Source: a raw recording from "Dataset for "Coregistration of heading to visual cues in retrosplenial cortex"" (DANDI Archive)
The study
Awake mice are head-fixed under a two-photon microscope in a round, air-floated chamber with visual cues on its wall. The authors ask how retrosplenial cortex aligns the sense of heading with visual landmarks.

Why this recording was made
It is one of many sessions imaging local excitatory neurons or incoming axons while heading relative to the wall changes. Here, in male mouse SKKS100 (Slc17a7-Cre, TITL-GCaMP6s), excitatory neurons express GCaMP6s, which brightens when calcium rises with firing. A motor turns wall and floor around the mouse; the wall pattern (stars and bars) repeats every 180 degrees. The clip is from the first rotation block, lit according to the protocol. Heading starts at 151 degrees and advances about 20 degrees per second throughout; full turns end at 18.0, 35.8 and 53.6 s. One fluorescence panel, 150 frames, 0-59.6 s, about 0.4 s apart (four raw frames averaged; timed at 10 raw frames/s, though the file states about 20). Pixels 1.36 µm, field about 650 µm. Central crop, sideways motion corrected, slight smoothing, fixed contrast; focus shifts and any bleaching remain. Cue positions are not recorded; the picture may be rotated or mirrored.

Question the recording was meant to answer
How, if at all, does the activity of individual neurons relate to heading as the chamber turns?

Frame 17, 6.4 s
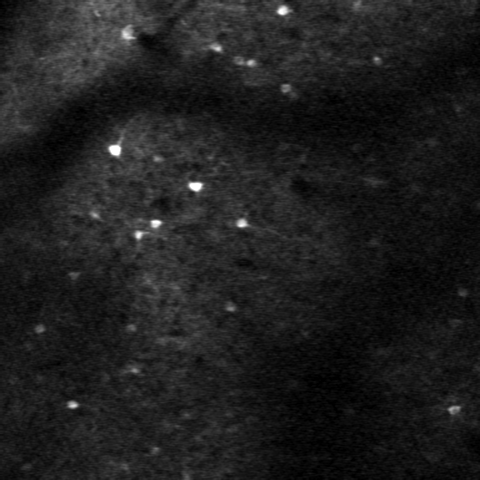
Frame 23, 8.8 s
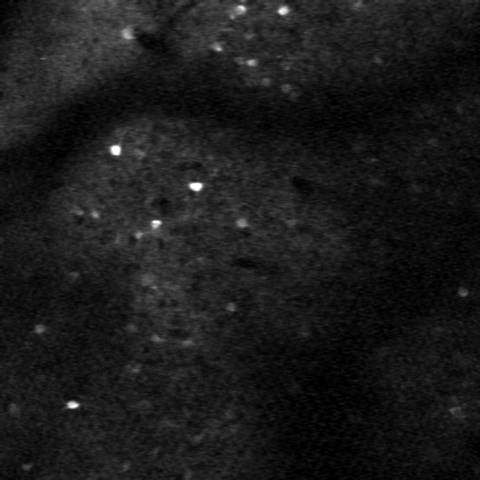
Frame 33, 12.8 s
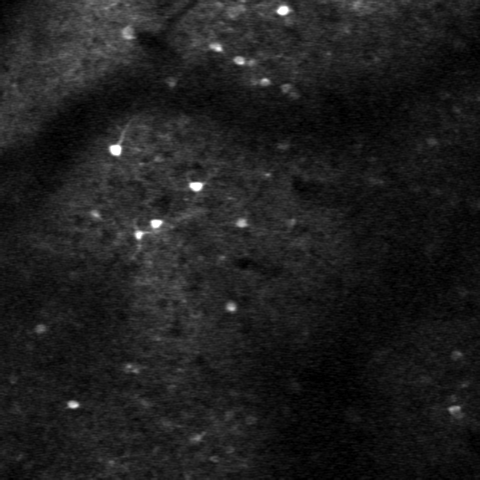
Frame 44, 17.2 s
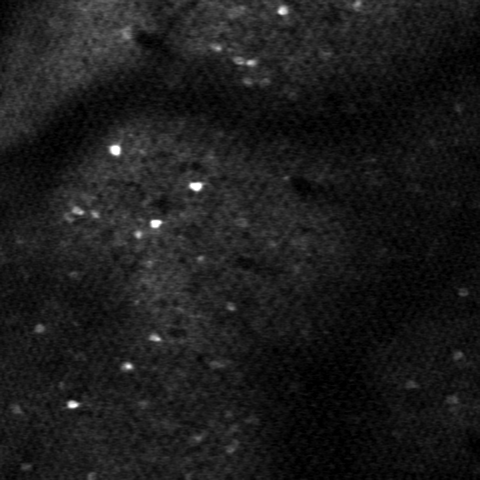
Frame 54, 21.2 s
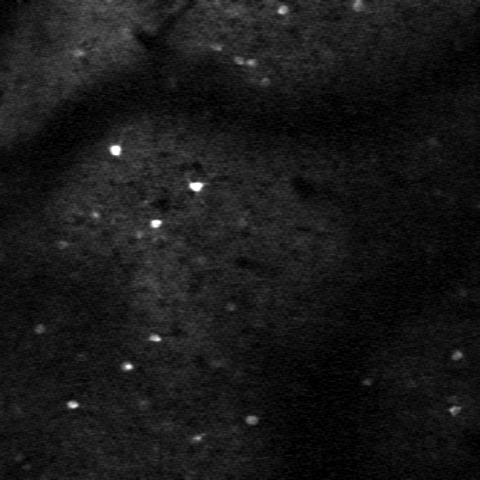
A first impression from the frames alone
The lower paired neuron fires in a roughly 4 s rhythm unrelated to heading, then stops. The notes test this cell only against heading. Read as a time series, its rises at about 22.0, 25.6, 29.6, 34.0, 37.6 and 40.8 s are 3-4.5 s apart, at scattered headings. Earlier rises (6.4, 10.8-12.8, about 16.8, 18-19 s) are less regular. After about 43 s only a weak rise at 47.6 s is seen. Several rises coincide with brighter neuropil. A slow rhythm of arousal, movement or breathing-linked state would explain why the heading matches came and went; this cause is inference. Six events chosen by eye can look regular by chance, and GCaMP6s decay sets a minimum spacing between visible events.

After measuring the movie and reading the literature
One neuron follows shared field-wide calcium pulses
During one minute of steady rotation, a patch of mouse retrosplenial cortex brightened 18 times at no fixed heading, and one neuron joined 9 of the 12 tested pulses in the first 42 seconds but none of the 5 later ones by the same measure; the cause was not recorded.

No eye, face, running or stationary-block record of this session was available, so the suggested cause, arousal or movement, is untested. The cell's own rhythm also fails the stricter test: with a two-second dead time its intervals could be chance (p = 0.13-0.29).

The rises themselves are real. The lower-left neuron brightens at 22.0, 25.6, 29.6, 34.0, 37.6 and 40.8 s with calcium-like decays, and they do not repeat with heading: turn-to-turn correlation is -0.12, against a median of 0.63 for simulated locked cells.

What changes is whose signal it is. With bright cells masked, the field pulses 18 times, every 3.4 s on average. Ten of the cell's 12 rises share a frame with a field pulse; shifting in time gives at most 4. The coupling is 0.80, or 0.81 with distant tissue, the highest of 120 candidate ROIs. The converse is weaker: the cell joins 9 of 17 tested pulses, 9 of 12 before 42 s and 0 of 5 after. It fades rather than stops, as do many early-coupled ROIs.

The field's regularity exceeds simulation (73% of power in one band, 0 of 3,000), but is weaker in the first half (47%) than the second (71%). It comes from one eight-percent excerpt, tested after looking.

Wall edges pass every 90 degrees, about 4.45 s, but 18 pulses do not lock to them (resultant 0.15). Gain change is unlikely, since pulse patterns differ. Focus is not fully excluded: at 46.8 s more ROIs dip than rise. Averaging hides cell-field order; indicator decay may contribute to the spacing.

Of four usable other movies, two (708, 634) lack the rhythm where an inserted copy is found. In 621 the copy is missed, so it cannot tell. In 706, the same mouse, power reaches the null's 99% line, so a weaker version is possible. Strong coupling appears in all four.

The best account is a strongly population-coupled neuron joining many shared cortical events. Retrosplenial groups that follow whisking (PMC11136495) and population coupling (PMC7224697) are known. The parts of the source paper read do not report this signal. What remains new is a regular pulse train in one minute, of unknown cause. Pupil or face video, and the full recording with its rest periods, would decide.

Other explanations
1. Private pacemaker in this cell (about 5%). Against: 10 of 12 rises share a frame with a field rise, the other two are within 0.8 s.
2. Heading or visual edges (about 4%). The wall is A-B-A-B, so an edge passes each 90 degrees, about 4.45 s. Against: 18 neuropil rises have resultant 0.15 at that spacing. A strictly periodic wheel fault: best scanned R 0.71 slightly exceeds the null 95% of 0.70, but at 1.55 s.
3. Neuropil spill into the soma (about 2%). Against: soma rises of up to thousands of units, neuropil rises 19-187; distant tissue gives 0.81. Paper-style subtraction lowers level correlation only from 0.53 to 0.46.
4. Laser, detector or light change (about 7%). For: amplitude scales with brightness (r2 0.90), and all 16 tiles and the dark region pulse too. Against: residual pattern repeats across halves (r 0.57), pulses differ in pattern (mean r 0.16), sawtooth shapes. Not excluded for part of the neuropil signal.
5. Focus shift (about 7%). Against: dips in 0-6% of ROIs, usually fewer than rises; sharpness r -0.05. For: at the 46.8 s pulse, dips (6%) exceed rises (1%), and match to the mean frame is lowest at 44-47 s. May contribute to the late drop.
6. Chance regularity: about 10% for the field; not excluded for the cell (p 0.13-0.29).
7. Processing. Averaging four raw frames sets 0.4 s resolution, hides the order of cell and field, and could alias rates near 2.5 Hz, though averaging attenuates them (inference). Event picking imposes at least 1.2 s spacing and GCaMP6s decay hides close events; this could produce part of the cell's regularity. The excerpt is 600 of 7,550 raw frames, so a regular minute could be a chance stretch. Intervals assume 10 raw frames/s; at the file's 20 they would halve.

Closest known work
Nearest opened: PMC11136495 (passages): two-photon mesoscope imaging in awake mice; groups of neurons, one dense in retrosplenial cortex, follow whisking without walking. Same: shared retrosplenial activity. Differs: behaviour recorded; no 3-4 s rhythm in passages read. What is left as new is only a regular 3-4 s pulse train during imposed rotation, clear in one movie.
PMC7224697 (passages): model and Allen visual-cortex data on strongly population-coupled neurons, citing Okun 2015 'soloists and choristers' (PMC4449271, not available). Differs: visual cortex, plasticity.
PMC10238096 (passages): cholinergic and noradrenergic axons covary with face movement below 1 Hz. A possible cause, not the same signal.
PMC8823706 (abstract only): angular head velocity coding in retrosplenial cortex; velocity is near constant here.
PMC13171287 (abstract only): population-coupled cells and cortical states in macaque visual cortex.
Stringer 2019 (PMC6525101) not available.

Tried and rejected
Heading locking at 1, 2 and 4 cycles per turn and other rates; turn-to-turn repeat with a synthetic positive control; shifts, jitter and sharpness as motion traces, with an imposed-shear control showing sensitivity at 1 px but not reliably at 0.5 px; gain artefact by tile scaling and split-half pattern; neuropil spill by distant tissue; saturation by dropping frames; rhythm insertion in other movies, which failed in 621 and made its absence there uninformative. The upper paired neuron was unusable: saturated in 118 frames. Crosshatch noise correlates moderately with the cell (r 0.36) and was not removed. One script failed and was rerun.

